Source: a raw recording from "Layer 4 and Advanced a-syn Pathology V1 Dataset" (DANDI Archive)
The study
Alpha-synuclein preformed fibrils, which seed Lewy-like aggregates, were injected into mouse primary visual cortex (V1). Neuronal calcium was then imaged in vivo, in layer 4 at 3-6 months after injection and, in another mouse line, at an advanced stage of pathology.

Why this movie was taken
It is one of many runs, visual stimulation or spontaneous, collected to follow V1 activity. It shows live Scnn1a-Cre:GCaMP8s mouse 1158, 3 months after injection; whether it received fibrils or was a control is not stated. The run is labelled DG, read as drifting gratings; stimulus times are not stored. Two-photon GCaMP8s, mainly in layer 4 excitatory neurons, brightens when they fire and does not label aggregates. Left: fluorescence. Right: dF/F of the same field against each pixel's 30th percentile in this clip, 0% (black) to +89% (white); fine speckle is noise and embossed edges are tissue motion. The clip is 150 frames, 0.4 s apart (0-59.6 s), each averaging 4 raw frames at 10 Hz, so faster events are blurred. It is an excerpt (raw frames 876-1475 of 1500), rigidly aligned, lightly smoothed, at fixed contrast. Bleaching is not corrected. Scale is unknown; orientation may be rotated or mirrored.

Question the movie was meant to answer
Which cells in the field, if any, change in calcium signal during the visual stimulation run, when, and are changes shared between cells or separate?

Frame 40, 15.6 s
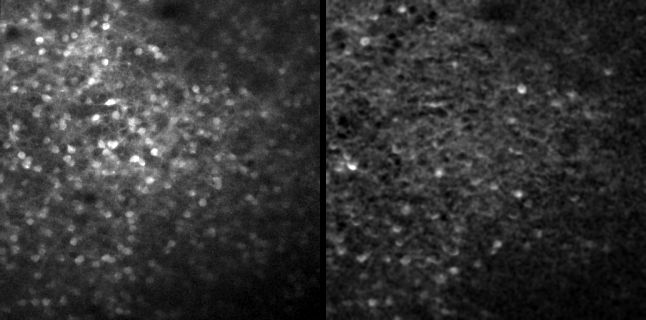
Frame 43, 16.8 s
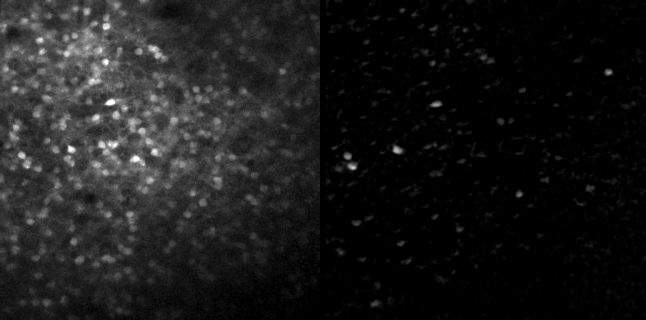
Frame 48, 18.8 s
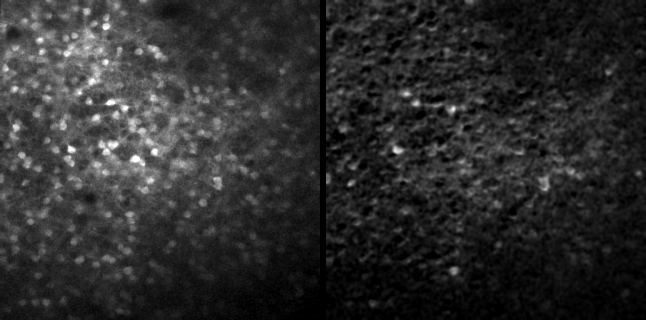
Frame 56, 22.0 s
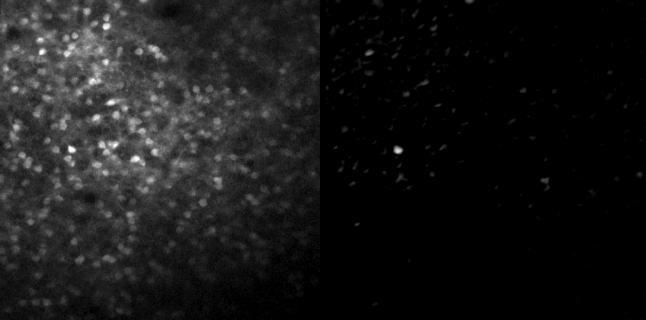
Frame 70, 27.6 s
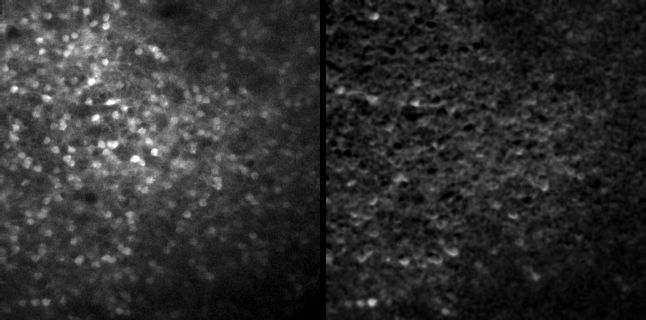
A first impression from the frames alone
One neuron flares about every 12 s in the quiet phase, roughly 2 s before the next strong shared rise. Seen in frames: what appears to be the same left-edge soma is bright at 13.6, about 25.2-25.6, about 37.2-37.6 and 49.2 s, when most of the field is low or only weakly raised. Strong shared maxima follow at 15.6, 28.0, 39.6 and 52.0 s. The notes reported the 25.6 and 37.6 s flares separately and did not link them. Inference: the cell may prefer one item in a repeating stimulus sequence, respond to stimulus offset, or fire in anticipation or as an early recruit. Caveat: it is also active around 42.8-45.6 s, so the repetition is imperfect, and four events are few.

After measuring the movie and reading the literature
Lone neuron flares late in a 4-second beat
A brain cell that seemed to flash every 12 seconds ahead of its neighbours fires at a fixed late point of a 4-second beat, probably the visual stimulus cycle, in most cycles, with responses that tend to be larger every third cycle in this one-minute clip.

The decisive test, sorting responses by grating onset, offset and direction, cannot be run: stimulus times are not stored and only 600 of 1500 raw frames are in the clip. A first test of a 12-second repeat came out negative (p 0.11), a second positive.

A site at the left edge brightens at 13.6, 25.6, 37.6 and 49.2 s, as the first reader saw. All four flares come from one spot, with tissue shifts below half a pixel. It has two lobes that rise together, so two touching cells are possible.

These are four of 14 peaks, and four of the five largest. Twelve of 14 fall 0.8-2.0 s into a 4-second beat, which explains the activity near 43-46 s that the reader called imperfect. The lock persists without background subtraction.

The 12-second pattern survives in weaker form. Every third beat the response averages 0.69 against 0.22 and 0.35 (p 0.011; 0.04 over six cycle lengths). Against it: a measure without a baseline gives p 0.085-0.12, there are five cycles, and the site was chosen for looking periodic. The next shared rise is also larger in that slot (p 0.028), and allowing for it leaves p 0.068, so the boost may be shared. I put a lasting 12-second modulation at about 40%.

The 4-second beat belongs to the field. It is clear in three of four other grating movies, weaker in the fourth, and absent from the one spontaneous movie, where 0 of 261 cells lock. All were averaged and excerpted alike, so processing is unlikely to create it. The excerpt, however, could make a 12-second pattern by chance, 0.4 s averaging blurs timing, and residual background may raise the number of locked cells.

This site peaks about 1.4 s after the population. It is 1 of 151 locked cells here in that late band; 20 of 488 occur in the four other grating movies (12, 3, 4 and 1). Of those 20, one passes the 12-second test, as chance predicts. A late phase automatically places flares before the next shared rise, so anticipation is unnecessary, though amplitude correlates weakly (0.34) with that rise. That 4 s is one grating trial and that the site responds to stimulus offset are inferences, the latter about 45%.

No source paper was found. The nearest paper opened, PMC9072422, shows ON and OFF neurons together in mouse V1. What remains new is one late-phase site with a possible every-third-beat boost. No cause, and no link to fibrils, was tested.

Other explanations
(1) Preference for one item in a repeating three-trial order, on top of the late phase. For: slot means 0.69, 0.22, 0.35; p 0.011, corrected 0.04. Against: 12 s waveform p 0.11; mean-window p 0.085-0.12; 2 of its 3 other strongest trials (0.50 each) lie in other slots. About 30%, compatible with the main explanation.
(2) The boost follows a shared 12 s modulation (arousal or grating order). For: the next shared rise also differs by slot (58, 36, 19 units, p 0.028) and removing it leaves the cell's test at p 0.068; shared signal p 0.007, uncorrected. Against: trial amplitude correlates only 0.34 with the next rise. About 25%; not exclusive.
(3) Anticipation or early recruitment. For: r 0.34 with next-rise size. Against: a fixed late phase produces the lead automatically, and leads over 11 peaks range 0.6-3.8 s. About 5%.
(4) Chance grouping of large trials, with the cell chosen for it: about 30% for the 12 s part.
(5) Processing artefact: neuropil subtraction, about 3% (lock and boost persist without it). Motion is unlikely. Two touching cells remain possible: two lobes, r 0.91.
(6) Spontaneous bursting, about 8%. Fibril effect: untestable, treatment not stated.

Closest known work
Nearest opened: PMC9072422, two-photon in alert mouse V1, about 25% of the data estimated as layer 4; 55% OFF, 27% ON, 18% both. Same: neurons in one field prefer opposite luminance changes. Differs: sparse bright and dark patches, not gratings. Left as new: only one late-phase site with a possible every-third-beat boost in this clip, a minor variant.
PMC6971207 (opened): layer 4 Scnn1a-Cre imaging, gratings 3 s with 5 s grey; no late-phase cells in passages read.
PMC7092962 (opened): about 90% of layer 4 neurons respond to gratings; no late-phase cells in passages read.
PMC8397766 (opened): gratings 2 s with 4 s grey in fixed order, so fixed sequences are used; different timing.
PMC8643497 (opened): synuclein-seeded cortex in vivo; no grating result in passages read.
PMC11039481 (not opened): delayed V1 responses to illusory gratings.

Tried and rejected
Withdrawn: my first draft's statement that a 12 s repeat adds nothing beyond the 4 s lock. It rested on a whole-waveform test (p 0.11); the amplitude test is more favourable (p 0.011).
Cycles of 8, 16, 20, 24 and 28 s: not significant.
12 s as a field-wide cell property: the waveform test passed 54-58% of cells here, falling to 26% after shared-signal removal, against 6-20% elsewhere including spontaneous, so that test is liberal. The amplitude test at each cell's own peak phase passes 4.8% here (chance), 13.4% after shared removal, against 5.5-8.8% elsewhere. The two tests disagree.
Shared 12 s modulation: p 0.007 here, p 0.36-0.995 in five other movies.
Repeated population pattern: trial correlation at lags 3, 6, 9 was 0.017, 0.057, 0.144, but -0.015 at lag 12.
Field matching: best 0.21 against a 0.997 positive control. A check crashed while plotting, after printing its numbers.
Cannot be run: sorting by grating onset, offset or direction; testing the full 1500-frame run.

